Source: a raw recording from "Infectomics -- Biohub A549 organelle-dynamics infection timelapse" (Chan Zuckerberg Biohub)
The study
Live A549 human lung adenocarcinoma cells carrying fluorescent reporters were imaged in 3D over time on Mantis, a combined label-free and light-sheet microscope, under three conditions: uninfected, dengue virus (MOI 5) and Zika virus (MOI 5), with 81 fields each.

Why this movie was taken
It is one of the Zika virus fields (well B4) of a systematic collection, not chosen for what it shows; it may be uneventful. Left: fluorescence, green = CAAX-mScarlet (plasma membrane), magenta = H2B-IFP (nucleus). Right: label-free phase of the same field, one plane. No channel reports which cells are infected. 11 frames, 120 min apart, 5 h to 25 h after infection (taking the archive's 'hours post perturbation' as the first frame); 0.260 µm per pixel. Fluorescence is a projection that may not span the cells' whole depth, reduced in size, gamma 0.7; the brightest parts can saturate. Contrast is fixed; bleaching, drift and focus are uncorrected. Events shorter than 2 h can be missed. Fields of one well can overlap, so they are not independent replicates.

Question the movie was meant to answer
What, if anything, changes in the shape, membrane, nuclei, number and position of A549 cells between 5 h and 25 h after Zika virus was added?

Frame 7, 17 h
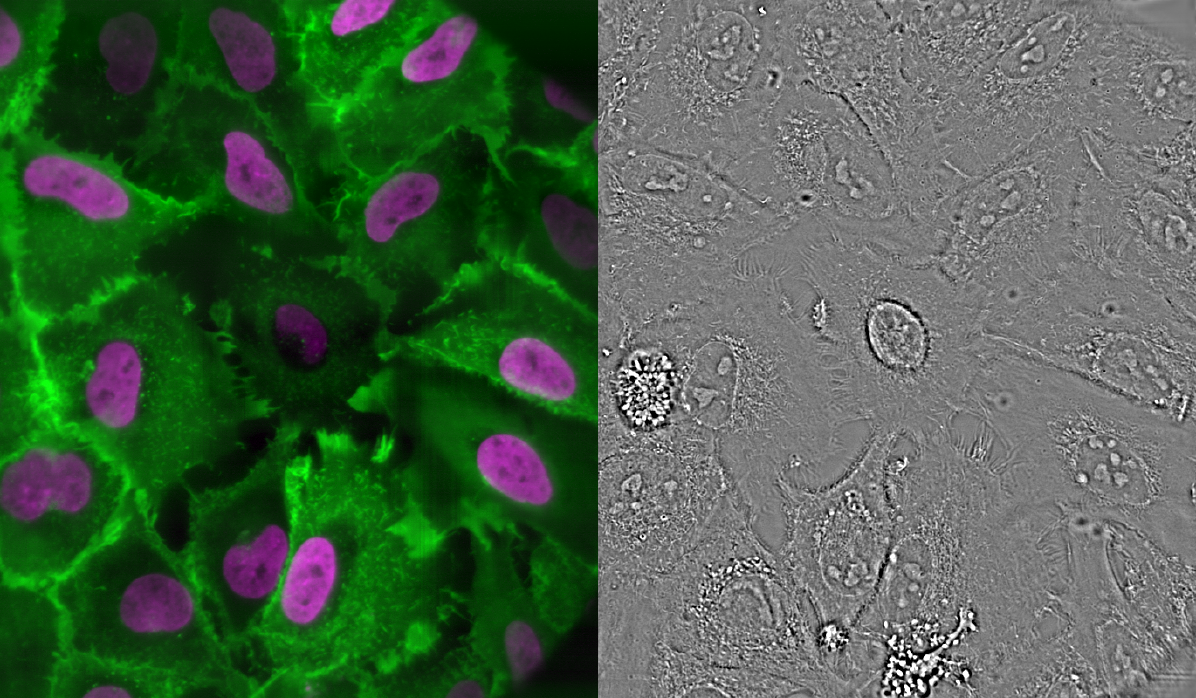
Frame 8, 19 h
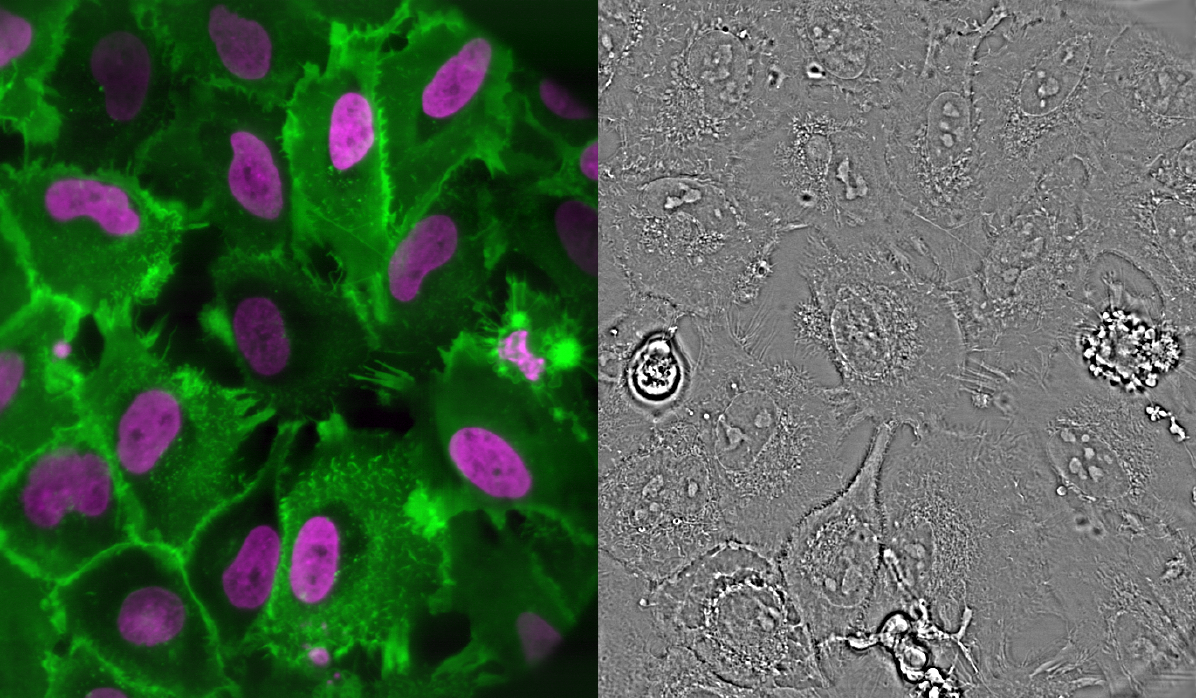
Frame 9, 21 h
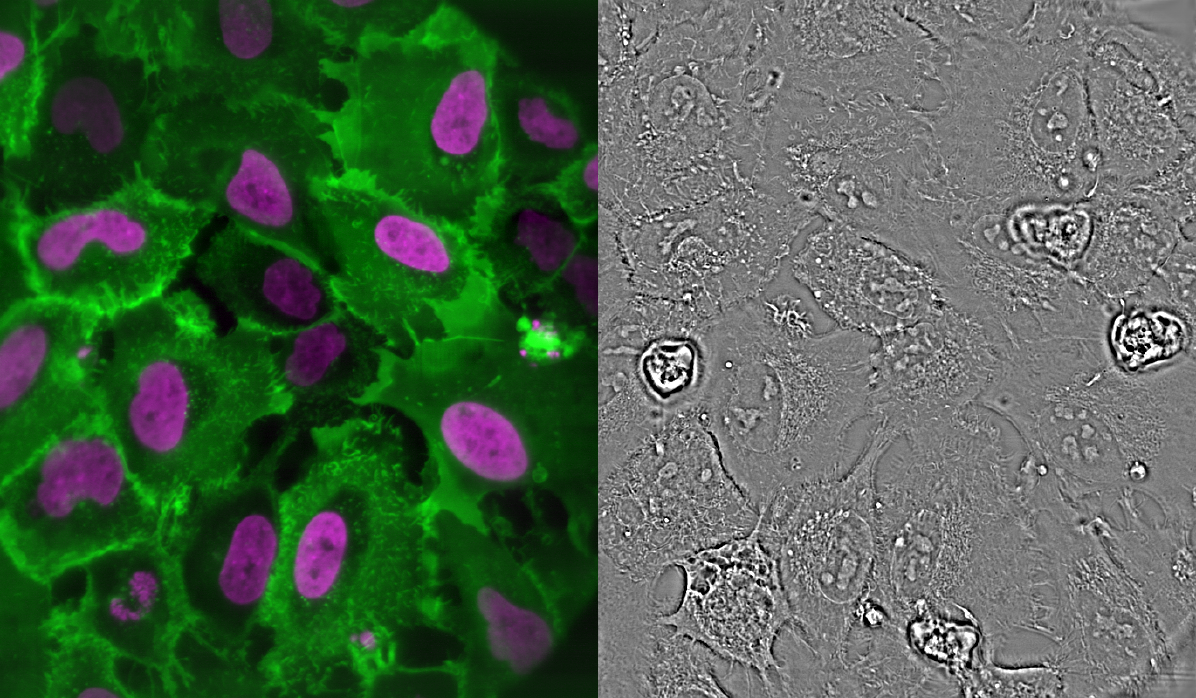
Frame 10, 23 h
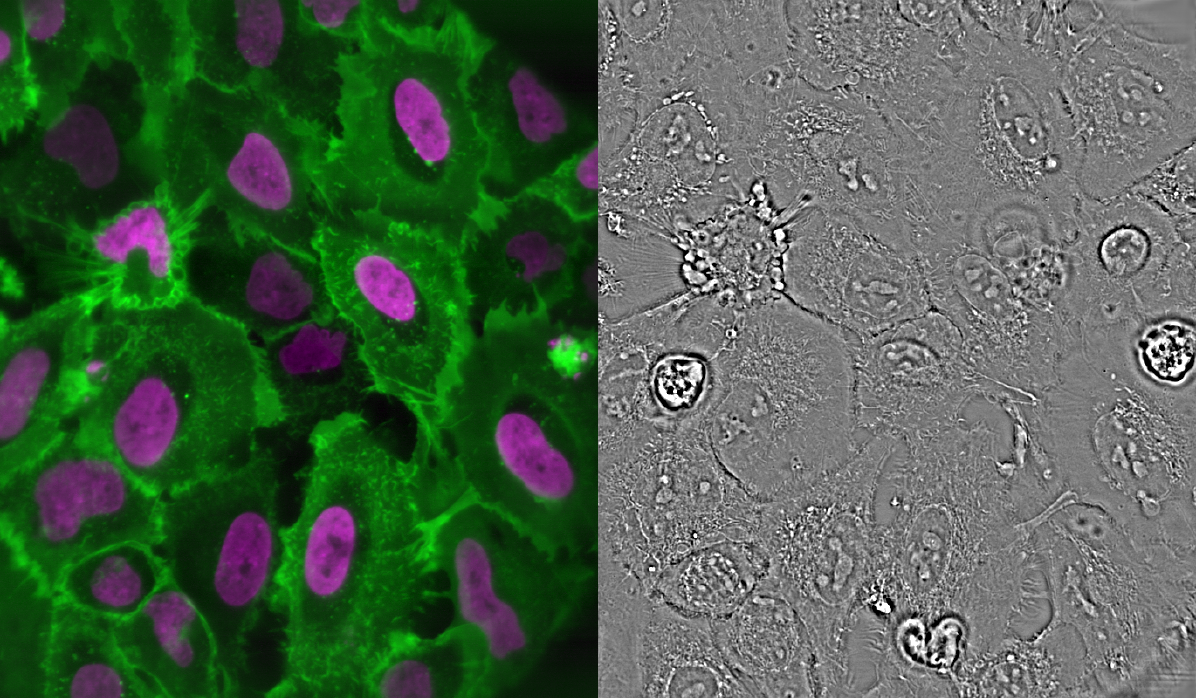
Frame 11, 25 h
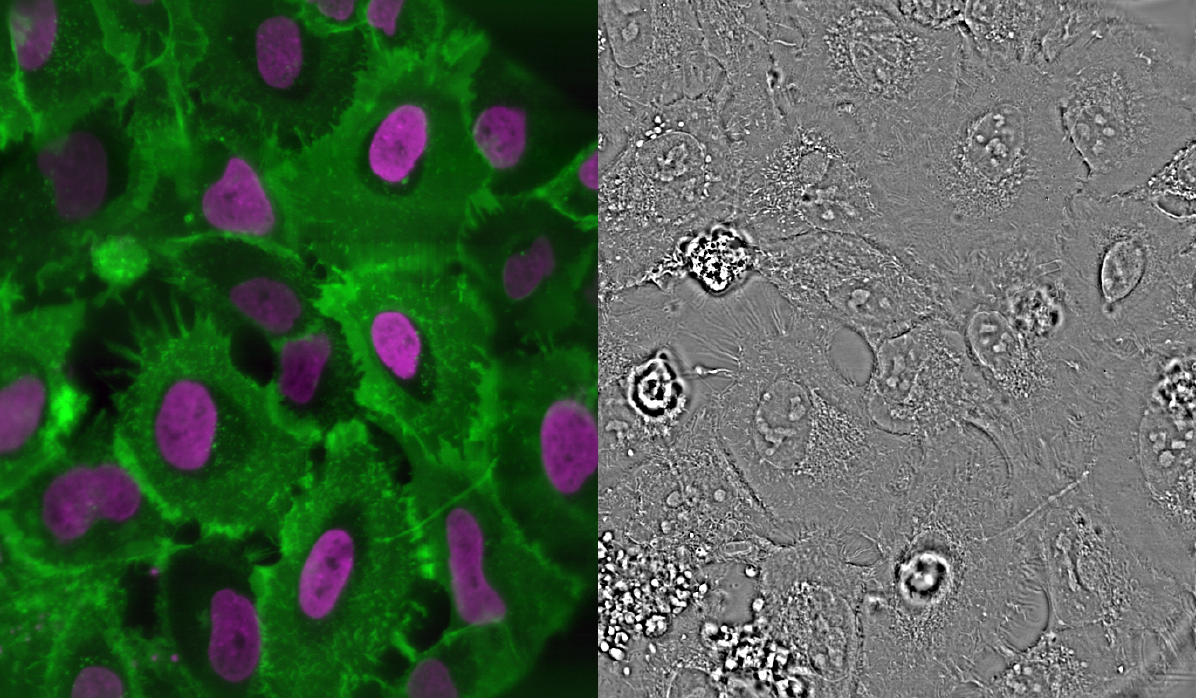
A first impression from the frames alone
A refractile, H2B-free mass travels with a living cell and loses contrast, as an engulfed corpse fragment might. Seen: a lens-like refractile mass appears beside this cell's intact nucleus at 21 h. At 23 h and 25 h it keeps nearly the same offset from that nucleus while the nucleus shifts toward the lower part of the sheet. Its phase contrast drops from sharp-edged to a dim granular cluster, with a faint round outline at 23 h. Known: epithelial cells can engulf apoptotic neighbours and digest them in phagosomes. A cell died close by at 19 h. Inference: co-movement and fading favour uptake or firm attachment over chance settling. The main rival is a vacuole or organelle cluster made by the cell itself, which would also matter in a Zika field. The notes record the mass but not that it follows the cell.

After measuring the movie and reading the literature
Possible dead-cell remnant moving with a living neighbour
In one Zika-exposed sheet of lung cancer cells, one grainy lump, possibly what was left of a cell that vanished nearby, kept about 14 micrometres from one living cell's nucleus over three images while that nucleus moved about 27 micrometres; whether it was inside that cell, stuck on it, or made by it could not be decided.

Whether the lump is inside the cell could not be tested: the z-stack is not in these files, no marker reports acidification, and the presumed death fell between two frames. What follows concerns one lump and one cell over three images.

When a cell in a sheet dies, neighbours may shed it or eat it. The first reader saw a refractile lump follow a living cell from 21 to 25 h. That part holds. The lump stayed 13.3, 14.6 and 14.0 µm from the nucleus while the nucleus stepped 13.1 and 14.5 µm, and of 13 nuclei tracked through these frames the host matches its steps best (summed residual 5.9 µm, next 12.1, median 21.0). A fixed speck shows no drift. It is new: texture beside the host nucleus rose from 1.6 to 4.6 times the frame median between 19 and 21 h.

The fading does not hold. Texture was 4.7, 2.6 and 4.1, and the lump passed from out of plane to the nuclear plane, so contrast cannot measure digestion. At 23 h it was no stronger than the region beside an average nucleus (median 2.7).

On origin, a dimmer neighbouring nucleus present at 15-19 h has no match at 21 h, and the lump appears 12.6 µm from its last position. Lack of H2B does not exclude a corpse, since one other dying nucleus almost lost its signal in one interval. A faint H2B speck in the lump at 25 h is weak support: 8.2% of random discs hold one as bright.

Against uptake, no membrane ring encloses the lump, unchanged CAAX above it fits a body on top as well, and one free-lying corpse also moved partly with its neighbour (residuals 4.5 and 7.1 µm). The projection merges depths and the phase panel is a single plane, so overlap could pass for enclosure; it could not produce the matched steps.

One of five other movies, a dengue field, shows a measured repeat over four frames (12.8-14.9 µm). A Zika field and an uninfected field show similar masses by eye. Nothing here is shown to be Zika-specific.

I give remains of a dead cell 0.7, taken up by 25 h 0.4, stuck on top 0.3, and a host-made cluster 0.2, which Zika's juxtanuclear vesicles in A549 make reasonable (PMC13288479). The record reports none of this. Engulfment of dead cells by non-professional phagocytes is known (PMC6695441); only the setting is new. Reslicing the archive's stacks through CAAX would decide.

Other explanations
1. Remnant stuck on the upper surface (about 0.3). For: out of plane at 21 h; no enclosing membrane; another corpse partly follows its neighbour. Against: sharp in the nuclear plane later. CAAX is not dimmed over it (0.229 inside, 0.208 around), but a clear body on top need not dim it, so this does not discriminate.
2. Vacuoles or organelle cluster made by the host, including a virus-induced one (about 0.2). For: at 23 h its texture is ordinary for a perinuclear region; H2B speck weak; Zika clusters replication vesicles beside the nucleus in A549 (PMC13288479). Against: rise from 1.6 to 4.6 between two frames; out-of-plane fringes at 21 h; a similar lump in a dengue field. The 21 h body and the 23 h cluster might also be two different things.
3. Loose debris settling by chance (about 0.05): host ranks 1 of 13, but only two steps.
4. Drift: excluded by the fixed speck. Focus: explains much of the contrast change.

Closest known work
Nearest opened: PMC6695441 (passages): 21 normal tissue cell lines, including BEAS-2B lung epithelium (11.5%), engulf necrotic cells of the same line, and states that cancer cells do so too. Same process; differs in dye-labelled mixing, no virus, no A549 in the passages read. PMC10837083 (passages opened): enterocytes engulf Salmonella-infected neighbours; differs in bacteria, mouse gut, fixed tissue and organoids. PMC13288479 (passages opened): asymmetric Zika replication vesicles in about 80% of infected A549 at 24 h; supports rival 2 but is immunostaining. PMC7448217 (abstract only): airway epithelial cells engulf apoptotic cells. PMC7349056 (abstract only): Zika-induced death in A549. What is left as new: only the setting, a label-free record of one lump moving with one cell in a Zika-exposed A549 sheet and one in a dengue-exposed sheet.

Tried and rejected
Fixed local-variance threshold failed to outline the lump at 23 and 25 h; replaced by coarse-band texture, within a circle placed by eye. Two of three drift templates did not lock (about 0.4); only one speck was used. H2B maxima in the plain mask (0.035, 0.032) are nuclear halo. The H2B speck as proof of a corpse was withdrawn after the random-disc test (8.2%). CAAX over the lump was dropped as evidence for uptake because it fits a body above as well. Counts of large refractile bodies rise in the main movie (2 to 6) but not in the other two Zika fields, so no Zika effect is claimed. Searches for flavivirus corpse uptake gave nothing closer.

